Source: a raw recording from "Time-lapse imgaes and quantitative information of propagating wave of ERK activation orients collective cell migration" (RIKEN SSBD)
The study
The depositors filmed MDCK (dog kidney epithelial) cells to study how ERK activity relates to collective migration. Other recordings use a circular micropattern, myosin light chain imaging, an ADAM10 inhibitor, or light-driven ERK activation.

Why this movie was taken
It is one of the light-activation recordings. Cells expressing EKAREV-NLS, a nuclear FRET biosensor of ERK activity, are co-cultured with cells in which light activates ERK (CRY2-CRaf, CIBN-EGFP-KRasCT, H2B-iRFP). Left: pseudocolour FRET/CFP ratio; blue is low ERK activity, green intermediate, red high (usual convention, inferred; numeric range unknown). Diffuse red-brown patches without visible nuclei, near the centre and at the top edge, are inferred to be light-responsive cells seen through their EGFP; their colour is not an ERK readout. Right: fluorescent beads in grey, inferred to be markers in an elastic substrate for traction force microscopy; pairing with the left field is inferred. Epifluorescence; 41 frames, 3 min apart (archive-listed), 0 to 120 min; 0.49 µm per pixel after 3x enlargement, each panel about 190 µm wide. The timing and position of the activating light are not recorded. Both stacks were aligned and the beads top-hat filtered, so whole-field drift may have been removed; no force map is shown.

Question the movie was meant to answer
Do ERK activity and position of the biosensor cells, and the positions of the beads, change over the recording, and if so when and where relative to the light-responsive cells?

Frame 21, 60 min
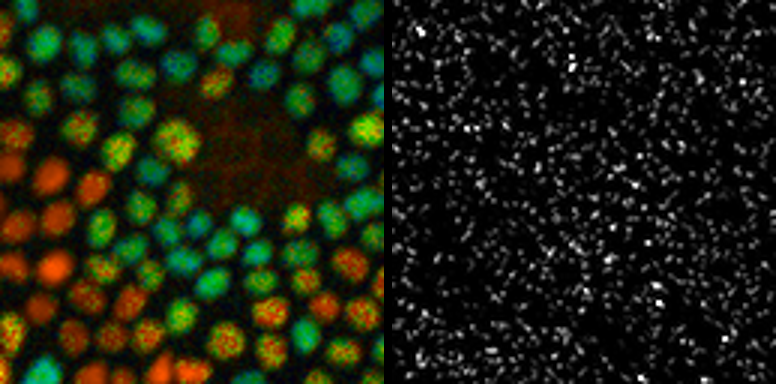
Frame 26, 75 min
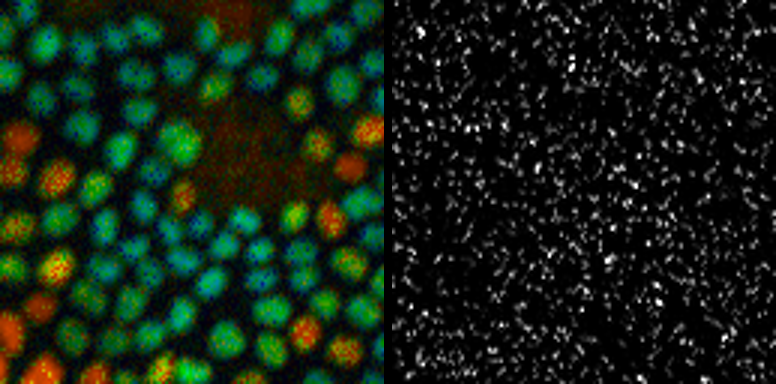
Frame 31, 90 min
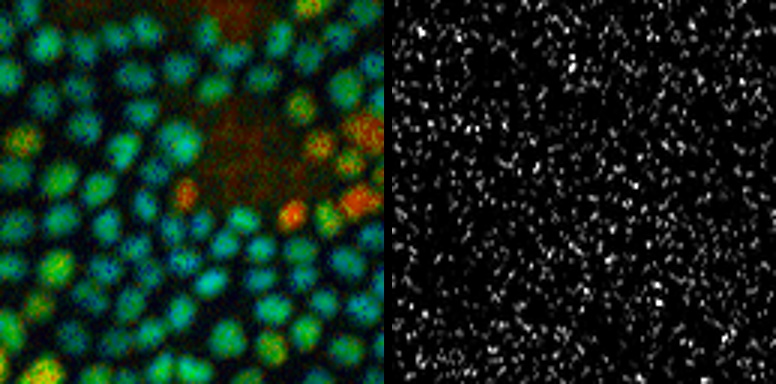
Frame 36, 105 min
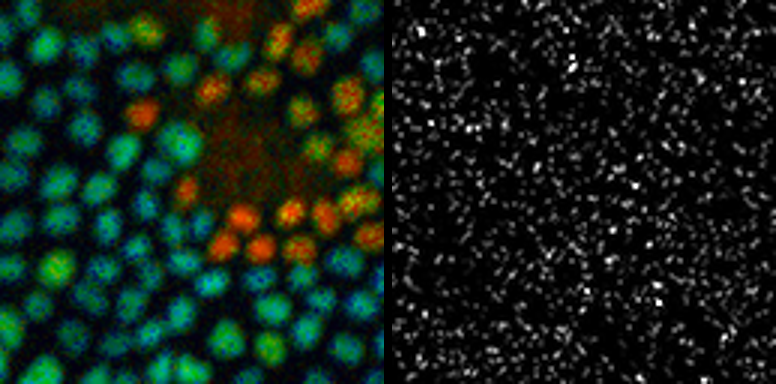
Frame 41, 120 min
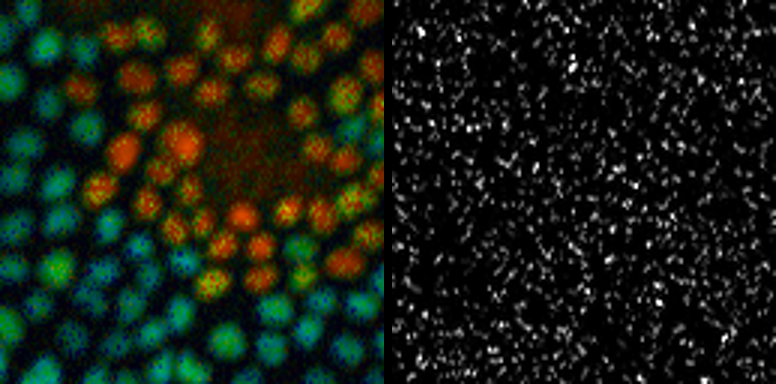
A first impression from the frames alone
The second ERK wave goes around the island instead of leaving it on all sides together. Seen: in the first wave, border cells on all sides fire between 6 and 15 min. The second is strongly staggered. Lower-right border cells are high by 84-90 min, lower and upper border cells by 96-99, an upper-left border cell at 102-105, the large left cell at 108-111 and the lower-left border cells at 114-120. Two arms seem to run around the rim from the right and close at the lower left. Refiring does not follow recovery order: a lower-left border cell that was low by about 39-42 min refires only at about 114, while the large left cell, low only by about 80 min, refires earlier. Inference: the second wave may be re-entry from the right-hand sector, which largely missed the first wave, travelling around the border as an excitable wave. This weakens the earlier reading of renewed input from the whole island. Uneven recovery or a second source at the top edge could mimic it.

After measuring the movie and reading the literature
Second ERK wave restarts on island's right side
Around one patch of light-responsive kidney cells, the second round of ERK signalling began in neighbours on the right at about 1 hour and came last, about 55 minutes later, on the lower left, but one movie cannot show whether it travelled around the patch or the patch restarted it unevenly.

What caused the second wave is untested: no light schedule, second island or single-pulse control is available. Two tests that a wave relayed around the rim from one seed should pass did not support it. Onsets show three separate minima around the rim, not clearly fewer than chance (p = 0.12), and only 22 of 36 cells had a neighbour firing in the preceding 15 min, as by shuffling (p = 0.32).

What is seen is a strongly staggered second round. In this one island, 13 of 14 measured border cells fired again. All six right-sector cells did so (58-84 min) before all seven others (92-113 min). Onset follows angular distance from the right (rho 0.92, leave-one-out at least 0.90), at three of four thresholds. Recovery time does not predict it (rho 0.22, p = 0.48).

Several details of the first report change. The right side restarts at 58 min, earlier than stated, while outer cells are still in the first wave. The first wave was itself staggered, 4 to 40 min, and included all six right border cells. Outside the right sector the second wave is no more spread than the first (SD 6.8 and 6.5 min). One lower-left cell never went low, and its neighbour waited until 113 min.

Cells farther out fired after inner neighbours (14 of 15 and 7 of 8), and neighbours were alike in timing (p = 0.001). Distance out plus distance along the rim fits best, but a point source on the right is close (AIC 273.9 and 278.7); simultaneous release is poor (300.3). So local spread from the right is plausible, and its path is unresolved. Continued island drive is a serious rival, because right cells fire at 34-66 min intervals and some barely rest. A dividing cell reddens at 78 min, too late to be first; EKAREV also responds to CDK1.

Could processing have made this? The data are a pseudocoloured, enlarged, aligned epifluorescence ratio, one field at 3 min sampling. No time averaging or projection is recorded. Alignment and colour scaling cannot order onsets by angle, but cropping hides sources beyond the right and top edges, colour compresses high ratios, and growing EGFP signal may tint some border cells.

The nearest paper opened (PMC8548211) already shows MDCK sender cells launching ERK waves in neighbours. What is left as new is the right-to-left order of a second round in one island, once. The likely source paper could not be read.

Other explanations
(a) Sustained or repeated island input with uneven response, about 35%. For: spread is outward from the border, right cells fire often, several separate rim starts, and outside the right sector the second wave is as synchronous as the first. Imaging light might itself activate CRY2 (established blue-light sensitivity; use here not recorded). Against: recovery time predicts poorly.

(b) Input from outside the field or the top-edge patch, about 15%. For: the right field edge is close, and a top-edge cell is high near 90 min. Against: the earliest cells touch the island, and outer upper-right cells fire only at 101-115 min.

(c) Mitotic cell as seed, rejected for the first onset. A far-right cell loses its nuclear outline at about 78 min and reddens; EKAREV also reports CDK1 in mitosis (PMC8548211). Three nearby border cells had fired 4-20 min earlier. Its earlier slow rise could be pre-mitotic, and an influence on later cells is not excluded.

(d) EGFP bleed-through, drift or display, unlikely for the wave. Island red rises from 24 to 51 and may tint border cells such as 207°. Other border cells stay cyan, then switch abruptly. Drift is nil.

(e) Uneven recovery alone, under 5%.

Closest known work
Nearest opened: PMC8548211 (Lin 2021; passages read). MDCK reporter cells beside MDCK cells with drug-inducible ERK activation; waves start at the interface and need EGFR ligands. Same: active sender cells launch waves in neighbours. Left as new: in one island, the second round starts in the right sector and comes last at lower left. No such order is in the passages read.

PMC7498266 (Aikin 2020; passages read): sustained RAF or MEK activity in MCF10A senders triggers neighbour ERK waves through ADAM17-EGFR. Same: sustained sender. Different: no angular staggering in the passages read.

PMC11902151 (2025; passages read): simulated ERK fronts that fail or spawn new fronts. Same: a way to get a new front. Different: channels, simulation only.

PMC9573968 (review; passages read).

Searches for spiral or re-entrant ERK waves gave mostly cardiac or generic models and no such ERK report; those were not opened.

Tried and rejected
Measurements against the reading:
- Threshold 0.35: angular order lost (rho 0.45, p = 0.12).
- Strict neighbour-preceded test: 22 of 36, p = 0.32 after removing late first-wave cells.
- Rim minima: 3, p = 0.12.
- Order within the right sector: not significant.
- Point source on the right: only 2.5-4.8 AIC behind the rim model; level with it before late first-wave cells were removed.
- Second-layer minus third-layer lag: p = 0.20 with late first-wave cells included, 0.023 without.

Methods dropped or repaired: island mask too small, replaced by Delaunay layers; border cell 259° recovered from fragments. My first version gave intervals of 87-106 min outside the right sector; the correct range is 66-106.

Rejected: recovery order, plane front, mitotic cell as first seed. Brightness shows no jump that reveals a light pulse, though a pulse need not show. Bead displacement was not measured. Two searches were refused.

